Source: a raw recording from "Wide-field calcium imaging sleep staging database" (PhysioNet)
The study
A collection of GCaMP recordings of 12 mice at 16.81 Hz, scored by the authors in 10 s epochs as wake, NREM sleep, REM sleep or artefact, for work on sleep staging. How the states were scored is not stated here.

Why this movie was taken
It is one minute of one recording of mouse Ms10, chosen by the people who prepared the movie to hold a change of state if there was one, not for what it shows. It is live widefield imaging of the whole dorsal cortex; GCaMP reports calcium and single cells are not resolved. The authors' scores are awake for 0-30 s and NREM sleep for 30-60 s; 10 s epochs do not fix the exact moment of change. One grey panel; the front of the brain appears to be up. Mid-grey is baseline, white +2.4%, black -2.4%; outside the brain is black. Contrast is fixed throughout but set for this movie alone. The 504 frames (about 0.12 s apart) each average 2 and are enlarged 4-fold. The whole-brain mean appears to have been removed, so shared slow waves are hidden and regions can look opposed. No scale, stimulus, exact genotype or region labels are given.

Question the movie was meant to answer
Does the pattern of cortical calcium activity differ between epochs scored awake and NREM sleep, and if so where and how?

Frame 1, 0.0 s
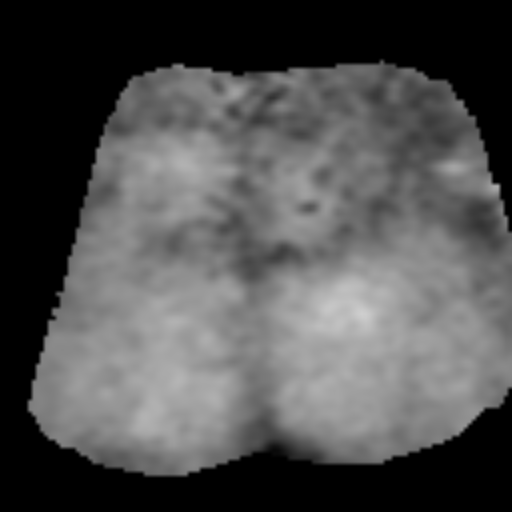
The dorsal cortex of a living mouse is seen here through the skull or a window: two hemispheres meeting at the midline, with frontal and motor areas in front, somatosensory cortex at mid-level and to the sides, and parietal, retrosplenial and visual areas behind. GCaMP brightens when calcium enters active neurons, so each point pools the spiking and dendritic input of many cells, smoothed by the sensor's slow decay. In other work, waking cortex is driven by thalamic input and by acetylcholine and noradrenaline, which keep neurons depolarized and let areas act semi-independently. As that drive falls in NREM sleep, neurons alternate together between active and silent periods, producing slow waves. The recording asks whether that shift changes which regions are active together.

The mouse is in an epoch scored awake, and its cortex shows modest regional differences. Posterior cortex in both hemispheres sits slightly above baseline, highest in a patch of probable parietal cortex beside the midline on one side, while much of frontal and anterolateral cortex on that same side is lower. The opposite frontal cortex is somewhat higher, so the hemispheres are not fully matched. With the whole-brain mean removed, these are relative levels, and fine midline mottling probably reflects vessels. One frame cannot identify the state.

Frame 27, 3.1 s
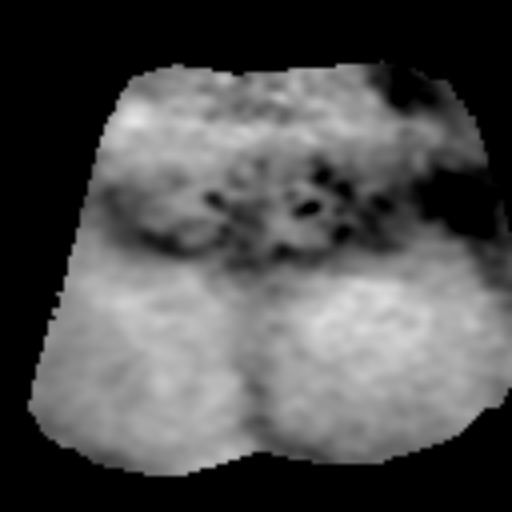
The cortex moves from weak regional differences to a strong front-to-back split, still within an epoch scored awake. Little changes for about 1.6 s. Then the lateral frontal cortex of one hemisphere drops abruptly below the display floor at 2.0 s, partly recovers and falls again. By 2.4 s a low band crosses both hemispheres near the probable motor-somatosensory border, while frontal cortex ahead of it rises on both sides. Parietal cortex dips at 2.4 s and then climbs on both sides together, by about half a percent at 3.1 s.

The two-sided band could reflect motor and sensory areas diverging as the awake mouse moves or changes arousal, but no behaviour is shown. Its small dark spots are already faintly present at the start and deepen in place, which fits vessels or bone seen through slightly shifted tissue, and the one-sided, sharp-edged loss suggests movement or shading more than neuronal silence. Removing the mean spreads so small a loss thinly, lifting other areas by no more than about 0.2%, so most of the paired parietal rise needs another source, neuronal or vascular. None of this indicates sleep.

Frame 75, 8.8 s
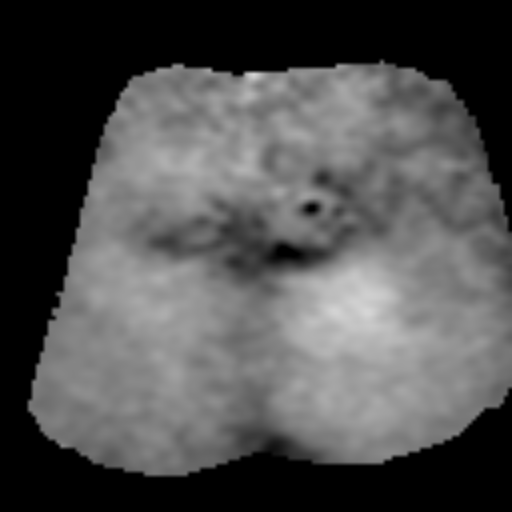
The awake-scored cortex takes both parietal areas through a repeated rise and fall, with peaks near 3.8, 6.1 and 8.1 s and a clear trough at 5.1 s. Both sides swing together, by about 1% around the first trough; the side of the lateral loss simply rides on a higher standing level. Paired parietal areas probably share fluctuating input through callosal and thalamic connections, as in other waking cortex, though blood volume could contribute.

The lateral loss follows its own course. It is deepest at 3.3-3.8 s, flickers at 4.9 s, is nearly gone at 6.0 s, returns within about 0.25 s at 6.2-6.3 s and clears by 8.8 s. Its return brings an abrupt 1% frontal rise on both sides and a brief flash at the posterior midline, which suggests a twitch or tissue shift. The first parietal peak coincides with the deepest loss, the second precedes its return and the third follows as it shrinks, and mean removal could supply at most about 0.2%, so the loss does not drive the parietal swings. The fixed dark spots and the low band near the midline persist, suggesting vessels contribute to that band. Nothing here marks a change toward NREM.

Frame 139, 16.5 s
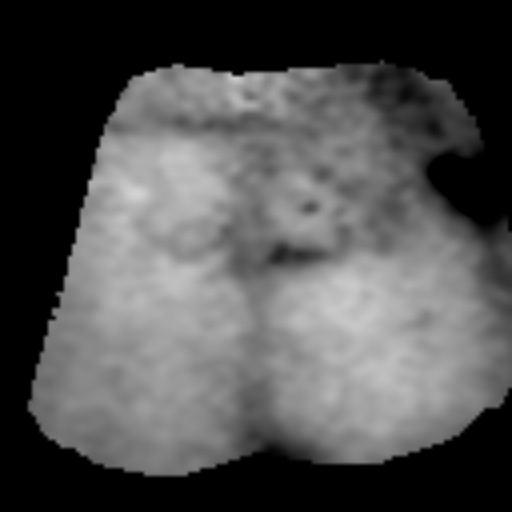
The awake-scored cortex keeps one parietal area higher than its partner, yet the two still fluctuate largely together. Both are high near 10.6 s and low near 12.9 s; a further rise at 13.8 s is stronger on the side of the lateral loss, which then flattens into broadly raised posterior cortex by 16.5 s. A standing difference of roughly 0.7% separates the sides. Shared input therefore fits the fluctuation, while blood volume, expression or optics could set the standing difference.

The low motor-somatosensory band on the loss side recovers slowly over these seconds, too slowly for a single burst of firing, and fits returning blood volume or tissue position. The anterolateral corner darkens by 14.0 s, as parietal cortex peaks, and largely recovers by 15.1 s. Lateral cortex darkens gradually from about 14 s, and by 16.1 s a smooth-edged notch lies below the display floor. Neurons do not fall silent along so sharp a border. In other recordings of this mouse a notch forms in much the same place, so a fixed edge or vessel beside shifting tissue is likelier than a wandering paw. Mean removal adds only about 0.15% elsewhere.

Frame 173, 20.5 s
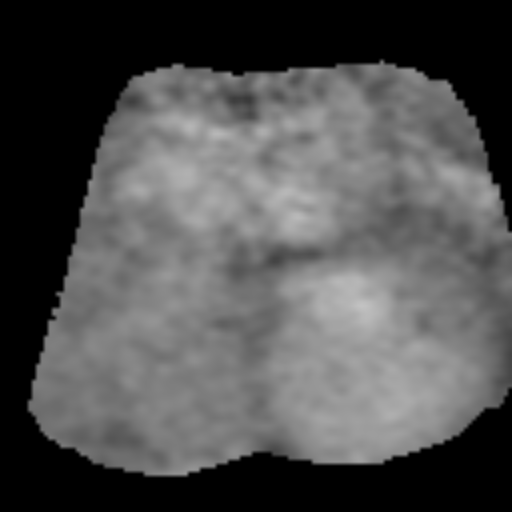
The awake-scored cortex gives up part of its posterior bias and shifts toward a higher motor and somatosensory level. Both parietal areas are high together near 17.1 s, while the lateral notch shrinks to an oblique streak. The partner area then falls by about 0.9% and is near baseline by 18.5 s; the area on the side of the loss falls by only half as much and stays high. This is a moment when the two sides do part company, so their input is not wholly shared.

At 18.5 s lateral cortex darkens again within one frame, irregularly, with a faint low band reaching both hemispheres, while visual cortex peaks on the side of the loss. An onset that sudden in a fixed place suggests a small movement of tissue or mouse. By 19.8-20.5 s medial motor-somatosensory cortex is higher on both sides, which could reflect shared sensorimotor drive in a moving mouse, though no behaviour is shown. The dark frontal spot fades by 20.5 s, so its contrast is not constant, as blood volume or tissue shift could produce. These changes do not identify NREM.

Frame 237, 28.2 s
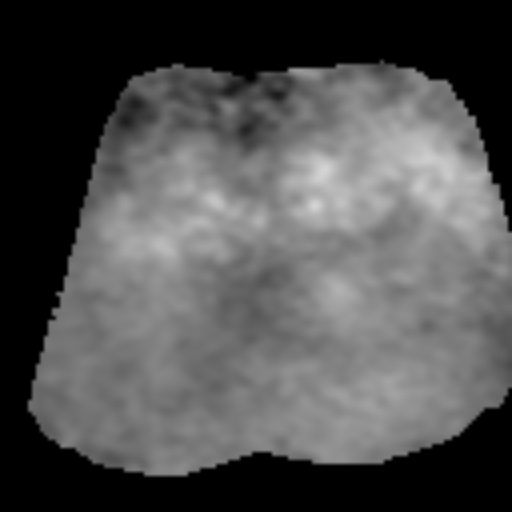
The awake-scored cortex swings between parietal and anterior dominance, with a sudden sensorimotor event in between. Both parietal areas rise together by about 1% to 22.9 s, fall by 1.3-1.4% to a trough near 24.7 s, then recover at 25.7 s, mostly on the side of the lateral loss. The anterolateral corner moves oppositely, darkest at both peaks and bright at the trough, so weakly labelled edge tissue may mirror the removed mean, or blood volume may change both.

At 24.6 s the lateral loss reappears within one frame, the posterior midline flashes, and somatosensory cortex of the opposite hemisphere brightens in a partial ring by about 1.5%. By 24.9 s motor-somatosensory cortex is high on both sides, and it eases by 25.6 s. A twitch could both recruit sensorimotor neurons and shift the tissue; the fine ring texture and one-frame onset argue that firing alone is not responsible.

By 26.8 s the formerly dark lateral cortex is bright, probably in face or whisker territory, and by 28.2 s the rise is broader and bilateral while posterior cortex sits near baseline. Shared sensorimotor drive could do this, although motion may contribute to the lateral flash. This anterior shift alone cannot show approaching NREM.

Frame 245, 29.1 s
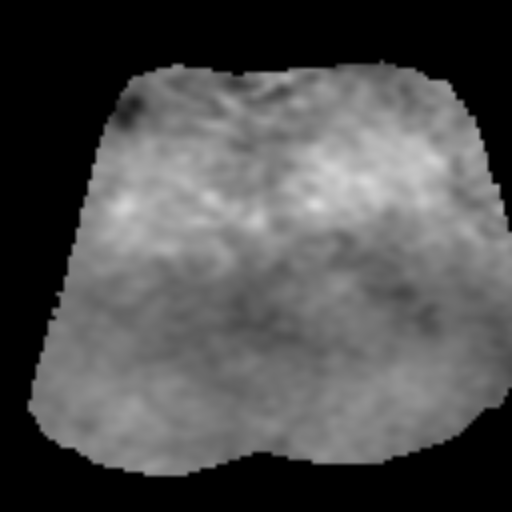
The awake-scored cortex holds its anterior dominance and sharpens it into a bilateral pattern. Motor and anterior somatosensory areas stay high in both hemispheres for the whole 0.9 s, while parietal and retrosplenial cortex near the midline sinks below baseline. The small parietal patch still visible at 28.2 s fades into that low zone by about 28.7 s, and probable visual cortex farther back stays nearer baseline. The two hemispheres probably share sensorimotor input through callosal and thalamic connections; with the mean removed, part of the posterior fall may simply mirror the anterior rise.

Frontal cortex ahead of the band stays low until 28.6 s and then recovers towards baseline, leaving one dark lateral corner. Its patchy texture changes from frame to frame, so tissue motion or vessels probably contribute. No lateral cover returns, making shading a poor explanation for the symmetric band. One sustained elevation is not a slow-wave rhythm, so it cannot identify approaching NREM.

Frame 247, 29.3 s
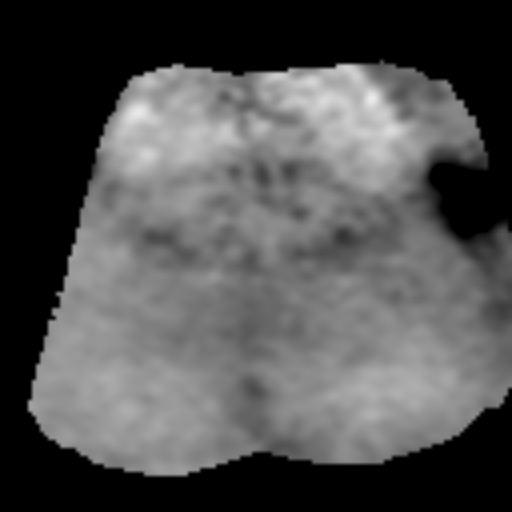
The awake-scored cortex abruptly gives up its motor-somatosensory dominance, and a movement of the mouse or its tissue probably explains much of the change. Within about 0.12 s, lateral cortex of one hemisphere falls from near baseline to below the display floor along a curved edge, and by 29.3 s the loss is a broad, smooth notch. Neurons sharing lateral connections would not fall silent so sharply, so something covers the cortex or tissue shifts past a fixed edge again.

At the same time, frontal cortex rises by about 1% on both sides, including the corner that was dark at 29.1 s, while the former high band drops into mottled tissue with paired dark spots near the probable motor-somatosensory border. Frontal motor neurons could be recruited during movement, but tissue shifting beneath vessels fits the mottling and speed better. The combination resembles the 6.3 s event. Visual cortex also rises by roughly 0.3%, more than the 0.1% or so that mean removal could add after so small a loss; the collapse of the motor band may supply the rest. This looks like waking movement, not a slow wave, though behaviour is unseen.

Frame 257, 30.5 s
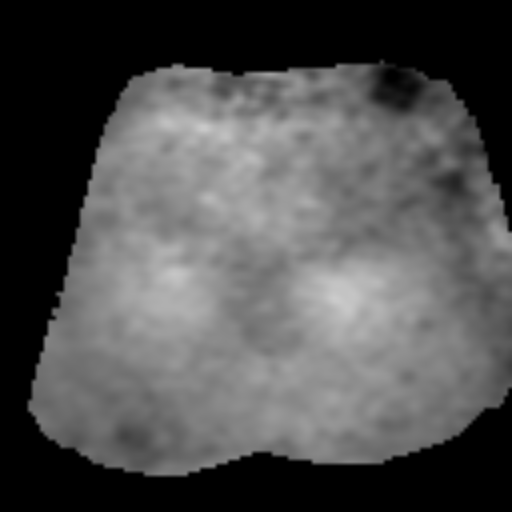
The cortex settles after the probable movement, and both parietal areas then rise as the record crosses into an epoch scored NREM at 30 s. By 29.6 s the frontal elevation and the mottled band with its paired dark spots have largely faded, a quick reversal that fits tissue moving briefly and returning. The lateral loss shrinks more slowly, breaks up by 30.2 s and is nearly gone by 30.5 s, as if tissue or cover eases back.

Parietal cortex brightens on both sides from about 29.6 s and peaks near 30.3 s. Each side gains the same 1.1% from its low near 29 s; the side of the loss only looks stronger because it starts higher. The loss is shrinking and its effect on the mean is about 0.1%, so mean removal explains this rise poorly, and a shared callosal or thalamic input, or blood volume on both sides, is likelier. The frontal corner darkens as parietal cortex rises, as it did in wake, so it probably mirrors the removed mean or shares the blood-volume change. The paired parietal pattern already occurred in wake, so half a second shows no distinct NREM signature.

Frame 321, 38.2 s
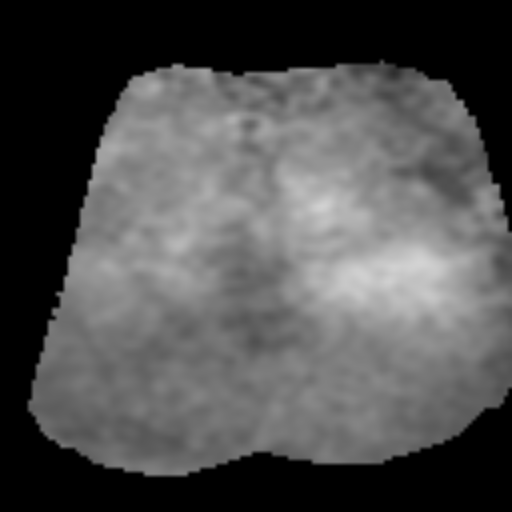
The cortex, now scored NREM, passes through small jolts and then builds strong activity mainly in one hemisphere. A brief lateral loss returns at 31.2 s. At 33.0 s, motor-somatosensory cortex drops on both sides for about 0.25 s while frontal cortex and the posterior midline flash, and a smaller lateral notch follows at 33.2 s. So short an episode with a sharp dark arc and a lateral notch fits a twitch or tissue shift better than neurons entering a shared silent period, and it matches the 29.3 s event. The mouse, or at least its tissue, has not become still.

The visual cortex on the side of the loss is high by 33.6-34.3 s, followed by parietal cortex at 35.7 s, with a weaker partner that peaks slightly later. After flattening near 37 s, a broader parietal-somatosensory band and medial motor cortex build from about 37.3 s and are high at 38.2 s; the partner hemisphere is modestly raised in motor cortex but not in parietal cortex. Here the two sides truly differ. This suggests regional recruitment, possibly a local slow wave of the kind known to be confined to single areas in mouse NREM sleep (PMC6342525), but one event cannot establish a rhythm.

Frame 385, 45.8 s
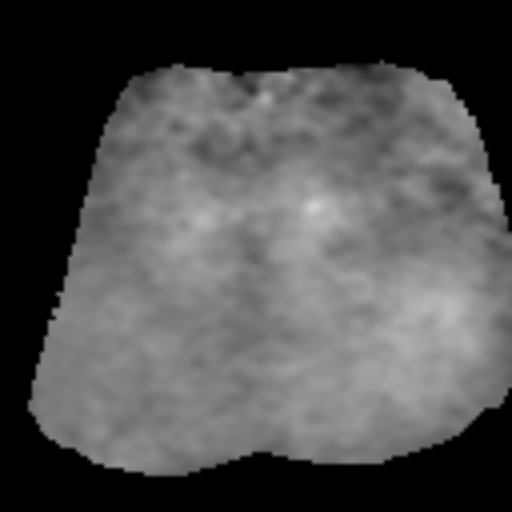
The NREM-scored cortex lets its one-sided parietal-somatosensory activity collapse, then recruits motor-somatosensory cortex on both sides as the sharp lateral notch returns. The parietal band is gone by 39.5 s and the cortex is nearly even at 40.7 s. At 40.8-41.0 s lateral cortex falls below the display floor within about 0.25 s. Motor and somatosensory areas rise on both sides by 41.3 s and stay high medially to 42.0 s, while the notch shrinks to a streak. The sequence resembles the events scored awake, so a twitch or brief arousal with shared sensorimotor drive is likely, though behaviour is unseen.

At 43.3 s medial motor cortex is high mainly in the hemisphere opposite the earlier band, and parietal-lateral cortex on the band's side is modestly low; that reverses by 45.8 s. Local groups of neurons may be entering active and silent periods at different times, as NREM slow waves can elsewhere, but the parietal swings here are the smallest of the record. The lateral line is bright at 43.3 s, then drops briefly at 43.5 and 44.9 s, which fits a vessel or bone edge shifting. One small medial motor spot stays bright, at almost the place that was dark early in the record, so it is probably a fixed tissue feature whose contrast changes sign.

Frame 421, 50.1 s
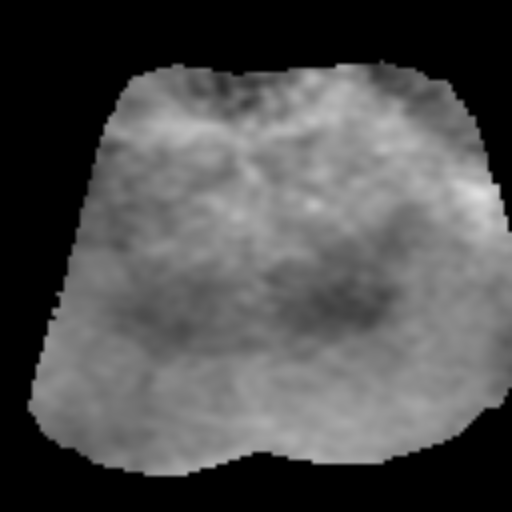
The NREM-scored cortex shifts toward frontal-motor dominance, and both parietal areas then drop quickly into a paired trough. Motor-somatosensory cortex dips briefly on both sides at 46.0 s and is modestly high by 48.0 s, while parietal-retrosplenial cortex near the midline begins to sink. The main fall comes in the last half second: parietal cortex is still within about 0.3% of baseline at 49.8 s and by 50.1 s has reached about -1% on the side of the usual higher level and -0.5% on the other. The lateral loss has cleared by 48.9 s, so mean removal cannot tie the trough to it. Parietal neurons on both sides may be entering a shared silent period, as in NREM slow waves elsewhere, though increased blood volume could also darken them. A milder version occurred during wake at 28-29 s, so the pattern is not unique to NREM.

The frontal corner darkens, then a smooth-edged lateral notch forms within about 0.25 s at 48.2 s and is gone by 48.9 s; lateral cortex brightens from 49.6 s as parietal cortex falls. Its return again fits tissue shift or covering, so a brief movement or arousal shortly before the trough is possible but unseen.

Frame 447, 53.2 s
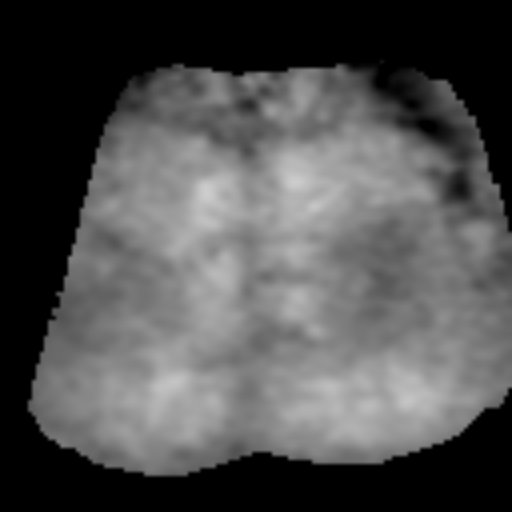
The NREM-scored cortex carries parietal areas through a trough, a rise and a second trough in about 2.4 s. Both sides climb from the 50.1 s trough to a peak at 51.4 s, by 1.9% on the side of the deeper trough and 1.3% on the other, while probable visual cortex falls. They drop again to 52.5 s, now mainly in the first hemisphere, where the low moves farther lateral by 52.7 s. Neurons may be leaving a shared silent period, firing together, then falling silent more locally, as in NREM elsewhere. Yet both parietal areas also rose and fell every 2 s or so early in wake, with swings of about 1%; what is new is mainly the larger swing on one side. One uneven cycle is not a rhythm, and blood volume could contribute.

By 53.2 s medial motor to retrosplenial cortex and visual cortex are high on both sides, with lateral cortex lower between them. The dark midline between the high strips probably marks the sagittal sinus. The lateral rim brightens at 50.6 s, then gives way to irregular dark patches, which fits shifting vessels or bone edges better than neuronal silence.

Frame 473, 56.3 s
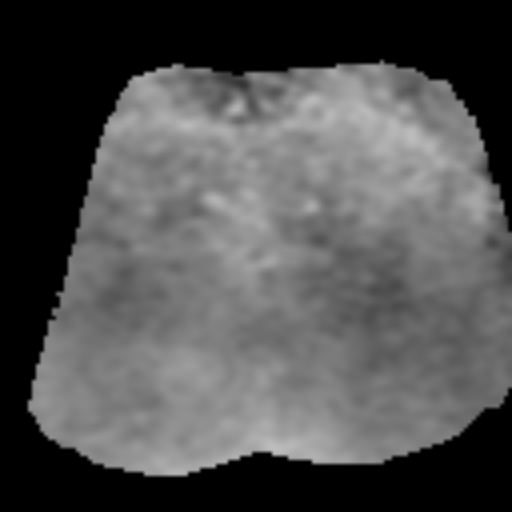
The NREM-scored cortex swings back to bilateral motor-anterior somatosensory dominance, while parietal neurons enter another paired trough, probably a shared silent period. Visual cortex is highest at 53.5 s on both sides, with a small paired parietal peak beside it, and flattens by 54.3 s. The parietal trough deepens to 55.0 s, eases only to about baseline by 55.7-56.0 s and is deepening again at 56.3 s, more on the side of the lateral loss. Parietal lows at 50.1, 52.5 and 55.0 s are about 2.4-2.5 s apart, suggesting recurrence near 0.4 Hz, slightly slower than the 0.5-4 Hz band usually used for NREM slow waves (PMC9942432). Their locations differ, and blood volume could contribute.

The midline and posterior edge, dark at 53.2-53.7 s, lose that contrast, and the posterior midline becomes bright by 54.8 s. My sinus explanation alone is therefore incomplete: if weakly labelled tissue there mirrors the removed mean, a hidden brain-wide rise and fall is possible. The lateral loss shifts backward and mostly clears by 55.8 s, after the trough has begun to ease, so it cannot by itself explain the paired pattern.

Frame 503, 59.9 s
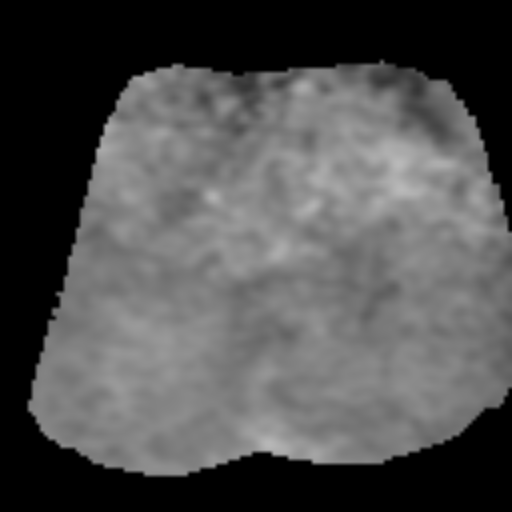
The NREM-scored cortex completes another parietal low-to-high swing, as large on one side as on the other. The trough is deepest at 56.5 s, lower on the loss side, while motor-somatosensory cortex ahead of it is high. Both parietal areas then climb by 1.3-1.4% to a peak near 58.1 s, with low visual and posterolateral cortex. The hemisphere opposite the loss ends up brighter only because its standing level is now the higher one, the reverse of the wake-scored seconds. Parietal cortex collapses by 59.3 s, leaving anterolateral somatosensory cortex high on both sides, and differences soften by 59.9 s.

Parietal neurons probably leave a shared silent period, fire and fall back, as in NREM slow waves elsewhere. The posterior midline is bright during the trough, loses that contrast during the rise and regains it at 59.3 s, which could mirror a hidden brain-wide swing, though blood in the sinus or tissue shift could do the same. This trough follows the last by only about 1.5 s, so the recurrence is not a regular rhythm. Alternation is larger here than in any earlier ten seconds, but parietal pairing was as strong in wake, so this minute shows no unique NREM signature.

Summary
Cortical neurons let calcium in when active, and GCaMP pools this over many cells. In other work, arousal systems keep waking cortex depolarized, and their withdrawal in NREM lets neurons alternate between active and silent periods. Here both parietal areas rose and fell together throughout, by about 1% in the awake-scored half (peaks at 3.8, 6.1, 8.1, 10.6 and 22.9 s) and at 30.3 s. One side rode about 0.6% higher until 25 s, a standing difference that then faded and reversed. Sudden lateral losses, often with sensorimotor or frontal changes (6.3, 24.6, 29.3, 33.0-33.2, 41.0 s), suggest twitches or tissue shifts in both halves. Motor-somatosensory cortex was high on both sides at 28.2-29.1 s. In NREM-scored cortex, a mainly one-sided parietal-somatosensory rise (38.2 s) gave way to bilateral motor-somatosensory activity (41.3-42.0 s). Parietal lows at 50.1, 52.5, 55.0 and 56.5 s, with rises at 51.4 and 58.1 s, probably reflect silent and active periods, though blood volume could contribute: an activity-independent marker changed by about 1% at locomotion onset (PMC12119086).

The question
Only weakly. Parietal swings are largest in the last ten seconds, reaching almost 2% on one side, but smallest at 40-50 s, also scored NREM. Nothing switches at 30 s. Parietal areas are as tightly paired in wake (correlation 0.81 for changes faster than about 3 s) as in NREM (0.78), so pairing does not separate the states. The most obvious change, from bright posterior cortex with a mottled dark motor band to an evener map, fades over about 25 s of wake and fits drifting blood volume or tissue position as well as activity. Late lows recur near 2.4 s, then irregularly, so no slow-wave rhythm is established. In other recordings of this mouse, paired parietal lows also occur in a minute scored entirely awake, and in another wake-to-NREM minute the larger swings begin ten seconds before the scored change. Removing the mean hides shared waves. One minute from one mouse cannot identify a state signature.

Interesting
1. The parietal areas differ in standing level, not mainly in fluctuation: about +0.6% on one side early, about -0.3% late. Other recordings of this mouse do not keep the early bias, so a fixed inequality of expression is unlikely and slow blood-volume or optical drift is likelier. Confidence is moderate. Test with haemoglobin correction and bilateral electrodes.

2. A sharp lateral loss begins abruptly thirteen times, seven in the awake-scored half and six in the NREM-scored half. It recurs in much the same place in three other recordings of this mouse, including one scored REM, but no matching notch was found in one recording of another mouse, whose field does not cover the same lateral spot. This favours small movements against a fixed edge or vessel over a passing paw, and means movement may continue after the score changes. Confidence is moderate that tissue or mouse moves, low on its cause. Test with video, muscle recordings and a calcium-independent reference channel.

3. The frontal corner and posterior midline tend to move opposite to parietal cortex, the corner most clearly in wake. Weakly labelled tissue may mirror the removed mean, exposing a hidden brain-wide swing; sinus blood and motion are alternatives, since the midline also flashes during the abrupt events. Confidence is low to moderate. Compare these edges with the unprocessed mean and a haemoglobin channel.

